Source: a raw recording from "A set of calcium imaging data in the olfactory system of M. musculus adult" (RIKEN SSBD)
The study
In vivo two-photon GCaMP imaging in adult mice of sensory neurons, their axon terminals in olfactory bulb glomeruli, and mitral/tufted cells, comparing activity under different nasal airflow (natural breathing, artificial sniffing, continuous flow) and during odors at several dilutions.

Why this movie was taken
It is one trial of a benzaldehyde/valeraldehyde series given with periodic or continuous airflow. Here the label indicates valeraldehyde 1:100 with continuous airflow instead of sniff pulses; the odor itself may be pulsed. The target is olfactory bulb mitral/tufted cells, inferred to be dendrites in glomeruli; the GCaMP variant is not recorded. Both panels show the same 509 x 24 µm strip, 0.66 µm per movie pixel. Top: gray fluorescence, fixed contrast, lightly smoothed. Bottom: dF/F against the 47-52 s mean, 4 µm blur: black no change, red +30%, yellow +80%, white +150% or more, blue -25%, cyan -50%. There are 207 frames, 0.106 s apart, each the mean of 3 scans, covering 47.0-68.8 s of a 76 s recording. Odor onset is not recorded; about 54 s is inferred from other trials. No motion or bleaching correction; detector offset not subtracted. The trial was not chosen for its content and may be uneventful.

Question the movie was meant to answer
Does calcium signal in this strip change around odor delivery under continuous airflow, and if so where, when and in which direction?

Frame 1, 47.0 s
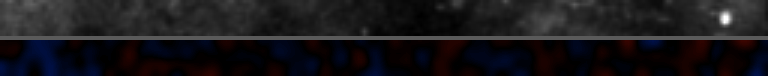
The strip probably crosses several olfactory bulb glomeruli, where mitral and tufted cells spread their apical dendritic tufts among sensory axon terminals. In mice, sensory neurons expressing the same receptor converge on the same glomeruli. An odor therefore drives glutamate release in a particular subset, and the dendrites there take up calcium through receptors and voltage-gated channels, which brightens GCaMP. Periglomerular and short-axon cells supply inhibition, so neighboring tufts can also fall below their resting level. Airflow matters because sniffing normally packages input into bursts, and many sensory neurons also respond to pressure. Continuous flow removes the imposed sniff pulses, so the trial asks whether valeraldehyde still drives, or suppresses, this output layer.

For now the dendrites appear to be at rest. Resting GCaMP forms diffuse neuropil, denser at one end of the strip and in a patch toward the other, with a dim stretch between them that could be a gap between glomeruli or tissue with little indicator. One compact spot, roughly 8-10 µm across, outshines everything; it may be a small cell body, a cross-cut process or autofluorescent material. The dF/F map holds only weak, scattered patches of both signs, including in the close-up, as expected from photon noise around baseline, and no glomerulus-sized domain stands out.

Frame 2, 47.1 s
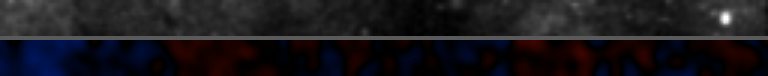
The dendritic tufts still show no odor response, but their resting calcium may not be uniform. At the denser neuropil end, a stretch that was already slightly below its baseline mean is now more evenly so, while the adjoining tissue and the patch toward the other end sit slightly above it. All of these deviations are weak. Their breadth, roughly 50 µm or more, is close to the size of a mouse glomerulus and wider than photon noise should produce after a 4 µm blur, so noise alone, as I suggested earlier, may not explain them.

One guess is spontaneous activity shared by the mitral and tufted dendrites within a glomerulus, with neighboring glomeruli at different points in their fluctuations. Small brain movements from heartbeat or breathing could produce the same pattern by shifting uneven neuropil through the focal plane. One 0.1 s step cannot separate these, and the change is not yet an event.

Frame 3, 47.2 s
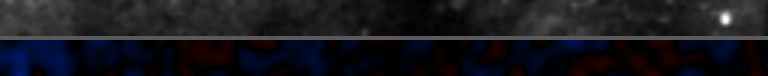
The tufts remain at rest, and this step splits the pattern I described. At the denser neuropil end, the tissue is still slightly below its baseline mean, by about 6%, for a third frame, although the deepest part of the dip has moved by several micrometers. The weakly raised stretch beside it has shrunk and broken up, with slightly lowered patches now next to it, and the patch toward the other end is again a mix of both signs.

Those raised stretches were only about 2% above their mean and lasted one frame, no more than the scatter elsewhere in the strip. That weakens my guess of shared glomerular activity for them, and noise or slight tissue movement fits better. The lasting dip is larger and could be slightly lower resting calcium in those dendrites, or a slow focal shift; three frames cannot tell.

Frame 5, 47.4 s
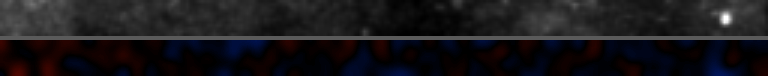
The dendrites at the denser neuropil end swing together from about 6% below their baseline mean to about 7% above it within 0.1 s, then fall partway back to a patchy, weakly raised level. The rise fills about 50 µm and stops near the edge of the denser neuropil, while the rest of the strip keeps its small mixed fluctuations. That boundary suggests one glomerulus's tuft acting as a unit, since mitral and tufted cells sharing a glomerulus are coupled by gap junctions and dendritic glutamate and can fire together without odor.

A brief spontaneous burst is therefore possible, and the partial fall is small enough to be either calcium clearance or noise. A small focal shift through uneven neuropil could do the same; the compact spot staying put argues only against sideways drift. The quick reversal rules out my earlier reading of the dip as a slow focal shift or steadily lower calcium. Well before the inferred onset, this is unlikely to be an odor response; repeats confined to this domain would favor neural activity.

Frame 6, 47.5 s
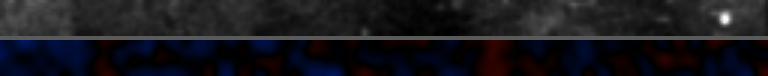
The dendrites at the denser neuropil end lose their slight rise and fall together to about 3% below their baseline mean, over roughly 50 µm, while the compact spot stays put. The change is only a few percent, and the speed of this GCaMP is not recorded, so the quick fall cannot exclude the spontaneous burst I suggested. Small focal shifts from heartbeat or breathing could also alternate the sign; a mouse heart beats several times per second, too fast for this frame interval to follow. I also said that repeats confined to this domain would favor neural activity, but uneven neuropil moving in depth could repeat there too, so repetition alone cannot decide.

Near the dim stretch, beside the other neuropil patch, a weak rise about 15-20 µm wide appears. Sparse signal there inflates dF/F noise, so only persistence would suggest a dendritic response. Nothing yet resembles an odor response.

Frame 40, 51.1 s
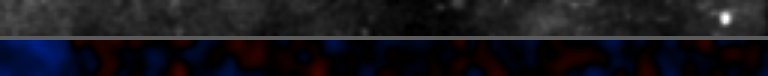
The dendrites at the denser neuropil end still fluctuate around rest, now clearly as a slow rhythm of roughly 0.9 swings per second that holds one sign for several frames. Over the last few seconds they have ranged from about 9% below to 11% above their mean, while the other domains stayed within a few percent. They sit slightly above their mean at 50.5-50.7 s, pass through a mixed state, then stay below it from 50.9 to 51.1 s. The swings stop near the dense neuropil's edge, about 50 µm in, which fits a single glomerulus; only the weak rise at 50.7 s spread further, roughly 170 µm into neighboring neuropil.

This persistence makes heartbeat a weaker explanation. Breathing-related focal shifts remain possible, but so is rhythmic mitral/tufted activity, with calcium clearing between bursts. The confined swings favor a local source, and they do not follow the compact spot's small sideways movements, though that cannot exclude movement in depth.

The small rise beside the dim stretch has gone, so it was probably noise. With onset inferred near 54 s, this is ongoing fluctuation that any odor response must exceed.

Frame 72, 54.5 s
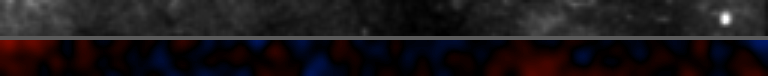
The dendrites at the denser neuropil end brighten again as a unit, but within the range of their ongoing swings, so this is not evidence of an odor response. A faint rise at 54.0 s gives way to values slightly below rest at 54.1 s. The domain then climbs to a peak at 54.3 s, averaging about 12% above its mean, and is partly faded by 54.5 s. The same domain reached about 11% at 50.4 s and 13% at 53.5 s, before the inferred onset.

The peak fills about 45 µm and stops sharply at the dense neuropil's edge. That confinement, with a rise and fall spread over several frames, strengthens the case for shared calcium entry in one glomerulus's tuft, although a focal shift through its uneven neuropil remains possible.

The neuropil patch toward the other end becomes raised by about 7% at its core only at 54.5 s. That core had been very steady, so this could be the foot of a response, but one frame is too brief to interpret. A rise well above the earlier swings, or in the quiet domains, would favor odor drive.

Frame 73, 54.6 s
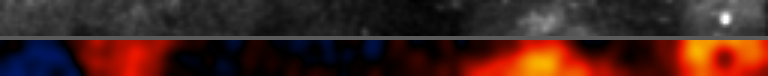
Three separate dendritic domains take up calcium together within about 0.1 s, the first change here that clearly looks like an odor response. The neuropil patch and the tissue around the compact spot rise to roughly 60-70% above baseline at their strongest points, and the domain next to the dense end to about 30%; the raw fluorescence brightens too. They span roughly 55-100 µm, and the one around the spot is cut by the strip's edge, with near-resting tissue between the domain near the dense end and the patch. That fits glomerular tufts receiving shared sensory input; mouse glomeruli have a median effective diameter near 78 µm (PMC12686850). Sideways movement would hardly produce this, since the compact spot stays put, and these domains had hardly fluctuated before. The spot's smaller fractional change suggests mostly constant fluorescence, such as autofluorescence.

The dense-end domain instead falls to about 6% below its mean. Periglomerular or short-axon inhibition could lower it, but similar dips came before, so persistence must decide. The timing supports onset near 54 s, without imposed sniff pulses.

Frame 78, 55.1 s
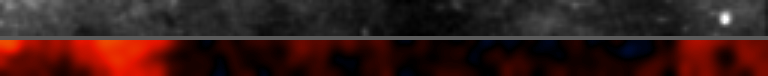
The odor-driven tufts fire a brief burst at staggered latencies rather than a sustained response. The neuropil patch and the tissue around the compact spot peak first, at 54.6-54.7 s. The domain next to the dense end jumps to about 85-110% at 54.7 s and peaks near 120% on average, 150% at its center, at 54.8-54.9 s across roughly 65 µm with sharp edges. The dense-end domain stays low until 54.7 s, then climbs to about 27% by 55.0 s, twice its earlier swings, so odor probably reaches it too, but late. By 55.1 s all are fading, with the patch almost at rest.

Different receptor sensitivity or local inhibition could stagger glomeruli this way. The stretch between the active domains dips by about 5%, and by about 15% in one small area, from 54.7 to 55.0 s, then recovers. That is several times its resting scatter, so calcium really seems to fall there, as inhibition through periglomerular or short-axon cells would produce, though one dip proves no cause. Adaptation, feedback inhibition, pulsed odor or residual breathing could end the burst. The largest signal loses most of its rise in 0.2 s, so this indicator follows calcium quickly enough to show such brief events.

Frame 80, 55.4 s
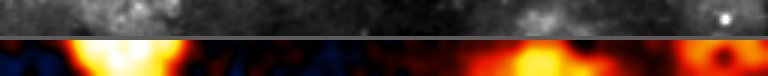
The same three tufts fire a second odor burst about 0.6 s after the first, so drive to this output layer is recurring rather than spent. By 55.3 s all three rise together. The tissue around the compact spot then levels off near 45%, about its first level, while the neuropil patch climbs on to about 90%, above its first peak, and the domain next to the dense end to nearly 130% on average and 150% at its center. My earlier suggestion that adaptation ended the first burst now looks unlikely.

The dense-end domain again moves opposite to its neighbor, sinking from about 16% to slightly below rest. A repeated dip while neighbors are active fits lateral inhibition through periglomerular or short-axon cells, or simply a later phase in a shared cycle; a second delayed rise would suit either a later drive or release from inhibition.

Without imposed sniffs, the rhythm might come from residual breathing, odor pulsing or bulb circuitry. The three tufts showed no such rhythm before the odor, so it seems to need odor as well; two bursts cannot tell more.

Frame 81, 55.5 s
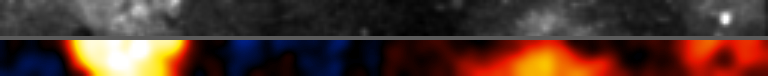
The second burst is ending in the same order as the first, so each tuft seems to keep its own place in the cycle. The neuropil patch drops from about 90% to 60% and the tissue around the compact spot from about 45% to 27%, while the domain next to the dense end stays near 130% on average, with its center at the 150% limit of the scale. A repeated order favors stable differences in input timing or local circuitry over chance, though slower calcium clearance after a larger rise could also prolong the signal.

The dense-end domain remains slightly below rest beside this active neighbor, as it did before its delayed rise in the first burst. The stretch on the active domain's other side is lowered again by up to about 5%, in patches roughly 20-30 µm wide, at the same phase as its dip in the first burst. Weak calcium dips on both sides, repeated with the neighbor's activity, suit lateral inhibition from that glomerulus better than noise does, but the movie does not show the inhibitory cells.

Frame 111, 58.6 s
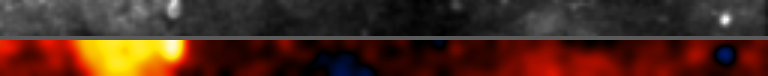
The tufts are still bursting about 4 s after the first odor response, on a steady cycle of about 0.6 s and with no adaptation: the domain next to the dense end keeps reaching the limit of the scale, and peaks in the neuropil patch have grown from about 60% to about 105%. In the latest cycle the patch and the tissue around the compact spot peak at 58.3 s. The domain next to the dense end peaks one frame later, at 58.4 s, and is still about 75% raised at 58.6 s, when the patch has fallen to about 20%.

A body about 8-10 µm wide at that domain's edge now stands out, staying near 70-85% when the surrounding tuft drops to about 40%; its level between bursts was only about 30% at 55.8 s. It is probably a juxtaglomerular soma, perhaps an external tufted cell, clearing calcium more slowly than thin dendrites and so accumulating it between bursts.

The dense end is up at 58.1 s, near rest by 58.4 s and rising at 58.6 s. It has repeated this in cycle after cycle, lowest as its neighbor rises and highest about 0.2 s after the neighbor's peak, so these swings are now tied to the odor bursts; later drive and release from lateral inhibition both fit. The stretch on the neighbor's other side also dips in each cycle, during and just after the peak. The compact spot has slipped sideways by about half a micrometer, too little to explain the bursts.

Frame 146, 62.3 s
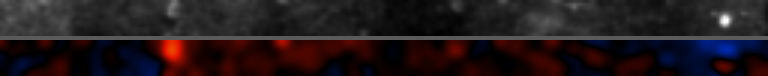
The odor-driven tufts go on bursting every 0.6 s, with little loss of amplitude, through a tenth burst that peaks at 60.1-60.2 s; then they stop. The patch is back at baseline by 60.7 s and the domain next to the dense end by 60.9-61.0 s. All three then sit a few percent below baseline, the patch only until 61.2 s, the domain next to the dense end until about 61.7 s and the tissue around the compact spot to 62.3 s. Odor offset is the likeliest cause, since full-size bursts do not end like gradual adaptation; the brief undershoot could be post-odor suppression.

The juxtaglomerular body clears far more slowly, from about 65% at 60.8 s to 35-40% at 61.7-62.3 s, which fits slow somatic clearance or some continued firing. The stretch beyond it, which dipped with each burst, is now about 8% above rest, perhaps a rebound or slow calcium in other processes.

The dense-end tuft still swings alone, averaging about 16% at 62.1 s within its sharp border, then returning near rest by 62.2 s. Its odor-time rises kept step with the 0.6 s bursts, so they were odor-linked and this is its slower ongoing rhythm resuming. The compact spot is lowered on one side and raised on the other, showing a sideways drift of about 1 µm. A small body beside the dim stretch has crept to about 15% without pulsing or fading, which fits that drift.

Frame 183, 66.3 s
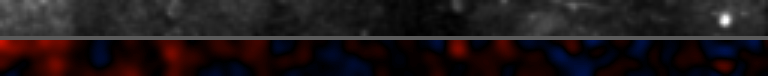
The odor-driven tufts stay quiet four seconds later, and the slower after-effects are fading. The juxtaglomerular body has fallen from about 35-40% to about 13-15% above baseline, steadily, with a time constant near 2 s, which favors gradual somatic calcium clearance over continued strong firing. The stretch beyond it, raised by about 8% after the odor, has sunk to 2-3%. The tissue around the compact spot, weakly lowered before, is back at rest, as expected if post-odor suppression were lifting. The spot keeps its raised and lowered sides, so the drift of about 1 µm remains while these signals decay; drift alone does not explain them.

The dense-end tuft still swings alone, with rises of 9-15% at 63.4, 63.9, 64.5-64.9 and 65.3 s. Near rest until 65.9 s, it climbs to about 21% on average at 66.2 s, more than in any swing before the odor, and has lost more than half of that by 66.3 s, filling 45-50 µm to its sharp border. Ongoing glomerular activity, perhaps airflow- or breathing-linked, fits this best, although focal motion remains possible. A small body beside the dim stretch holds near 15%, unchanged over these seconds; lasting drift fits that better than activity.

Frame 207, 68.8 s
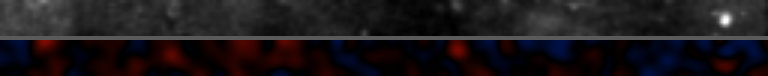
The odor-driven tufts remain without bursts, so the response has ended within this record. The dense-end tuft still wavers, with rises of about 10% around 66.6 and 67.1-67.9 s, then slightly below baseline at 68.2-68.4 s and back near rest by 68.8 s. This last swing is much smaller than the 66.2 s rise, and either ongoing glomerular activity or breathing-linked focal motion could produce it.

The juxtaglomerular body has sunk further, from about 13% to about 9% above baseline, as expected if its calcium is still clearing toward a small remainder; low-level firing or the persisting drift of about 1 µm could leave that remainder. The tissue around the compact spot stays within about 1% of baseline on average, so no lasting suppression is visible there. The spot's opposite-signed sides and the steadily raised small body beside the dim stretch persist, as expected from drift.

Overall, three tufts burst ten times, every 0.6 s, from 54.6 s, without imposed sniff pulses, and were quiet by 61.0 s, while a fourth at the dense end swung weakly in a later phase of the same cycle. Lateral inhibition is suggested by phase-locked dips but remains unproven, as does the source of the rhythm.

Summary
Mitral and tufted cells probably collect sensory input through dendritic tufts in glomeruli, where excitation admits calcium and brightens GCaMP. From 47 to 54.5 s most of the strip stayed within a few percent of rest, while the dense-end tuft swung by about ±10%, roughly 0.9 times per second, within its border. At 54.6 s three other domains, about 55-100 µm across, rose together: the tissue next to the dense end, the neuropil patch and the tissue around the compact spot.

They then fired ten bursts 0.60 s apart without adapting. The domain next to the dense end peaked one frame (0.1 s) after the patch in all ten and cleared calcium only partly between them. All were back at baseline by 61.0 s, after a last burst at 60.1-60.2 s, with a weak undershoot. During the bursts the dense-end tuft locked to the same cycle, peaking about 0.2 s after its neighbor, and the stretch on the neighbor's other side dipped by a few percent each time. A probable juxtaglomerular cell body accumulated calcium across bursts and cleared it over seconds.

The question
Yes. Calcium rises in three domains from 54.6 s, close to the inferred onset. Average peaks reach about 60-105% in the patch, 40-50% around the spot and 130% in the strongest domain, whose center clips at 150%. The dense-end tuft rises weakly and late, by 10-30%. Decreases are small: phase-locked dips of about 5% beside the strongest domain, and an undershoot of 3-5% after offset. A sideways drift of about 1 µm limits what slow, weak changes can show.

The movie clearly answers whether, where, when and in which direction calcium changes. It only partly answers the odor question, because onset is unrecorded and there is no blank. A sniffed valeraldehyde trial of the same field helps: the strongest domain again bursts about every 0.6 s, but the patch and the tissue around the spot already pulse with each sniff before odor and then fall about 8-9% below their sniff-driven mean. The same odor thus adds activity in those two tufts under continuous flow and lowers it during sniffing, one trial each.

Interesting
1. Bursting recurs at 1.67 per second without imposed sniff pulses, matching the artificial sniff period used in this series. The responding tufts show no such rhythm before or after the odor here, though two pulse strongly with sniffs in clean air, and a benzaldehyde trial under continuous flow behaves similarly in the strongest domain. Pulsed odor delivery is therefore the likeliest pacemaker; mitral and tufted cells can follow odor pulses at 2 Hz and beyond (PMC9145232). Residual breathing or bulb circuitry is less likely but not excluded. Recording odor concentration, nasal pressure and breathing, then varying the pulse rate, would decide.

2. Tufts occupy different phases: the patch and spot tissue first, the strongest domain 0.1 s later and the dense end about 0.2 s after that, while nearby tissue dips. Receptor sensitivity, lateral inhibition or slower clearance after a larger rise could contribute. The order is reliable, its cause uncertain. Faster imaging with a wider display range, simultaneous terminal imaging and blocking inhibition would test it.

3. The probable juxtaglomerular body falls from about 65% at 60.8 s to 35-40% at 62.3 s and 9% at 68.8 s, with a time constant near 2 s, long after its tuft is quiet. Slow somatic clearance explains most of this; continued firing or drift may supply the remainder. I am moderately sure it is a cell, but not of its type. Motion-corrected volume imaging, cell-type labels and targeted recording would decide.

